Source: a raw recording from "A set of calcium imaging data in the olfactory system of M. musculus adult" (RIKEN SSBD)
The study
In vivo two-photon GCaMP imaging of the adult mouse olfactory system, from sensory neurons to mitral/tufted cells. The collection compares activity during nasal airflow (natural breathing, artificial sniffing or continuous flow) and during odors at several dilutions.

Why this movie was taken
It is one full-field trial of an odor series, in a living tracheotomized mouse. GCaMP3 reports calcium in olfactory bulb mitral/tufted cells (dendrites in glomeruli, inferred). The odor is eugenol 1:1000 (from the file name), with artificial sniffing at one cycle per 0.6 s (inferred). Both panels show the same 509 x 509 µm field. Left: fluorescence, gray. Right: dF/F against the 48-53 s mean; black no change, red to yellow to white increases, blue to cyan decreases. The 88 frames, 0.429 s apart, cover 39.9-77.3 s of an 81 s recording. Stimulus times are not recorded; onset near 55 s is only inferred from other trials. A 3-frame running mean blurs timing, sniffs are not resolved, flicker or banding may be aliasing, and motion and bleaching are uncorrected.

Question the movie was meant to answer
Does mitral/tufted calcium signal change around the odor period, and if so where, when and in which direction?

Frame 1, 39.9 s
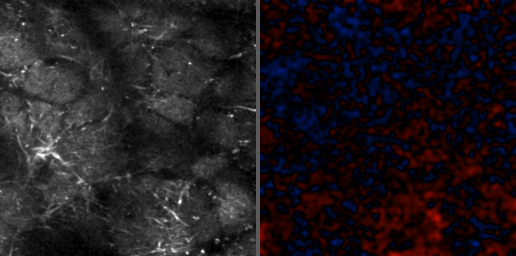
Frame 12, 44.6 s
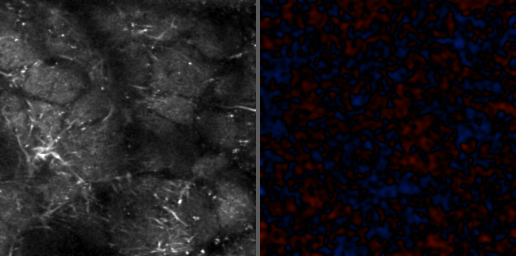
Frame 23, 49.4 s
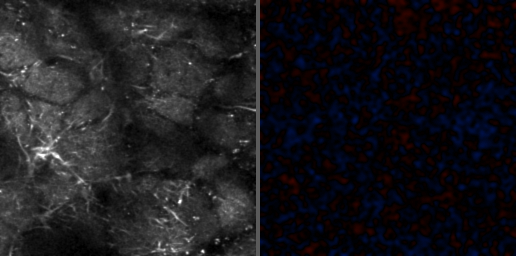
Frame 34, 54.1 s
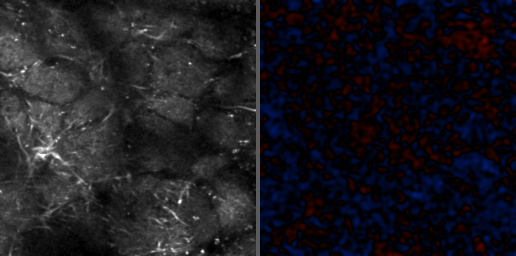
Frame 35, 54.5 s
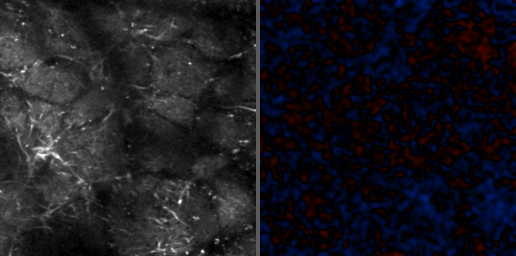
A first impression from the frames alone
Post-odor undershoot follows prior airflow coupling rather than the size of the odor response. Frames: after about 67.4 s the small round glomerulus, the large territory and the left edge territory fall below baseline. The equally or more strongly excited elongated glomerulus and the lowest strong territory decay to near baseline with little or no trough. The notes report that trough depth follows the pre-odor 1.5 s ripple, not peak excitation, in all three trials. Inference: the undershoot may unmask lost tonic airflow drive, so only glomeruli with such drive can go negative. That would let airflow sensitivity predict after-effects, unlike simple recoil from strong excitation.

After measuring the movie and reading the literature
Sniff-driven bulb regions dip after the odor ends
In one mouse smelling eugenol, 5 of 7 excited patches of the olfactory bulb that already pulsed with each puff of clean air fell clearly below their resting level when the odor ended, against 1 of 6 excited patches with little pulsing, but why they dip is untested and the deepest dip kept its pulsing.

Eugenol excites many olfactory bulb territories between about 55 and 67 s in a mouse on artificial sniffing. When the odor ends, some fall below their starting level. The first reader proposed that they are the ones already driven by clean air. What could not be tested comes first: there is no trial without airflow, no other odor, no other field. The cause is therefore open.

The ranking is real in this field. The 1.5 s ripple before the odor is the alias of the 0.6 s sniff, since its phase slopes down the scan lines in the aliased direction in all 12 region-trials. Across 13 excited regions trough depth follows ripple (rho -0.66, p about 0.02) and not peak (0.04), and does so in 3 of 3 trials with ripple measured in the other two. As a count it is softer: 5 of 7 coupled regions reach -0.10, against 1 of 6 weakly coupled ones. The elongated glomerulus, with a peak of 1.71 and almost no ripple, does not dip; the small round one, with peak 1.03 and the largest ripple, falls to -0.34. The lowest territory cannot be a counterexample, being nearly black at baseline and not finished decaying.

Slow decay is a serious rival. With decay time held constant the relation over all 13 regions is not significant (-0.46, p 0.11); without the lowest territory it is -0.64 (p 0.02), and among nine fast-decaying regions ripple alone gives -0.68 (p 0.05). The excerpt ends at 77.3 s, which cuts slow decays short. The running mean shrinks ripple equally everywhere and cannot make the ranking. Regions were drawn after viewing the maps; a block grid agrees (-0.52 to -0.61), but blocks are not independent.

Is the trough lost airflow drive? If so, pulsing should fade in it. It nearly vanishes in the left edge, weakens slightly in the large territory, stays in the small round glomerulus, which has the deepest trough, and is unclear in two more. So one of five fits well. Coupling does not fix the sign either: two of two coupled, odor-suppressed glomeruli rebound upward, and an uncoupled glomerulus in the upper left rises by a third after the odor.

A modest reading, inferred, is that ongoing sniff-driven activity leaves room to fall, and adaptation or inhibition after the odor uses it. Detectable suppression is already known to depend on baseline activity (PMC6597857), which makes part of this expected. The nearest paper opened, PMC3578271, reports respiration-locked background and rebound after inhibition in juxtaglomerular cells. Ranking troughs by sniff coupling was not found, but the probable source, Iwata 2017, could not be opened.

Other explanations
1. Slow decay hides the trough: 45% as a major contributor, not exclusive. For: decay time predicts trough (rho 0.70) and removes significance of ripple over all 13 regions (partial -0.46, p 0.11). Elongated and lowest take about 4 s to fall to 1/e, most dipping ones 0.5-0.8 s; left low was still falling near the end. Against: without the lowest, partial -0.64 (p 0.02); among 9 fast-decaying regions rho is -0.68 (p 0.05); elongated reaches baseline and goes no lower than -0.04.

2. Recoil from strong excitation: under 10% as sole cause (peak rho 0.04), but it may modulate depth: peak -0.49, p 0.14, without lowest and elongated.

3. Lateral inhibition from neighbors still active: 20%. For: elongated and lowest stay active while others dip. Against: the adjacent odor-suppressed lower-right glomerulus rises then. Not separable without axon imaging.

4. Sniffing stopped at odor offset: under 5%. Ripple persists in the small round, large and suppressed glomeruli.

5. Motion, bleaching, scaling, averaging: under 5% for the 68-71 s troughs. Shifts at most 0.15 px, saturation at most 0.8% in any region. The running mean shrinks ripple 5-fold by the same factor everywhere, so it cannot create the ranking; it does blur onset. Picking a minimum could favor rippling regions, but by only about 0.008 after further smoothing (ripple 0.041 x 0.188), and the 68-71 s mean gives -0.47 to -0.51 over blocks. Excerpting at 77.3 s does matter: it cuts the slow decays short. Region choice after viewing is a residual bias, offset only in part by the block grid.

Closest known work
Nearest opened: PMC3578271 (passages). Same: respiration-locked background activity, and rebound above prestimulus firing after odor inhibition (4 of 7 neurons). Differs: juxtaglomerular cells; no undershoot of excited cells ranked by respiration coupling. Left as new: that ranking.

- PMC8059884 (opened in passages): mitral/tufted suppression often accompanies glutamate falling below baseline. Same reduced-drive logic; concerns odor-evoked suppression.
- PMC6597857 (opened in passages): detecting suppression with GCaMP depends on baseline activity. Same floor effect, which makes part of this finding expected; no post-odor analysis in those passages.
- PMC3610170 (opened in passages): odor-offset responses follow sniff bursts in awake mice; sniff timing changes there.
- PMC6397952 (opened in passages): mitral/tufted cells sensitive to concentration decrements; no link to airflow coupling.
- PMC12506969 (opened in passages): airflow sensing in the bulb; no such trough in passages.
- PMC7335155 (opened in passages): mixture antagonism in sensory neurons.
- PMC8474650 (opened): no match to the undershoot terms.
- Iwata 2017: not opened; known only through a check.

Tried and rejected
- Real 1.5 s rhythm: rejected by row-phase slopes before odor. Two of the three during-odor slopes in the lower-right suppressed glomerulus were positive (0.11, 0.77), where ripple is nearly absent; treated as unreliable.
- Shared F0 denominator, drift, motion, saturation, off-frequency noise: do not explain the ranking.
- Sniffing stopped after odor: rejected.
- Peak as sole predictor: rejected.
- Lowest territory as counterexample: rejected.
- Ripple lost in every trough: rejected, strong in 1 of 5.
- Uncoupled regions show no after-effect: rejected by the upper-left round glomerulus, and mid-right (ripple 0.004) dips -0.06 to -0.09 in all trials.
- Ripple explaining trough depth independently of decay in the full set: not established (p 0.11).
- Within suppressed blocks, ripple vs 68-71 s signal: 0.17, 0.07, 0.84 over trials, inconsistent.

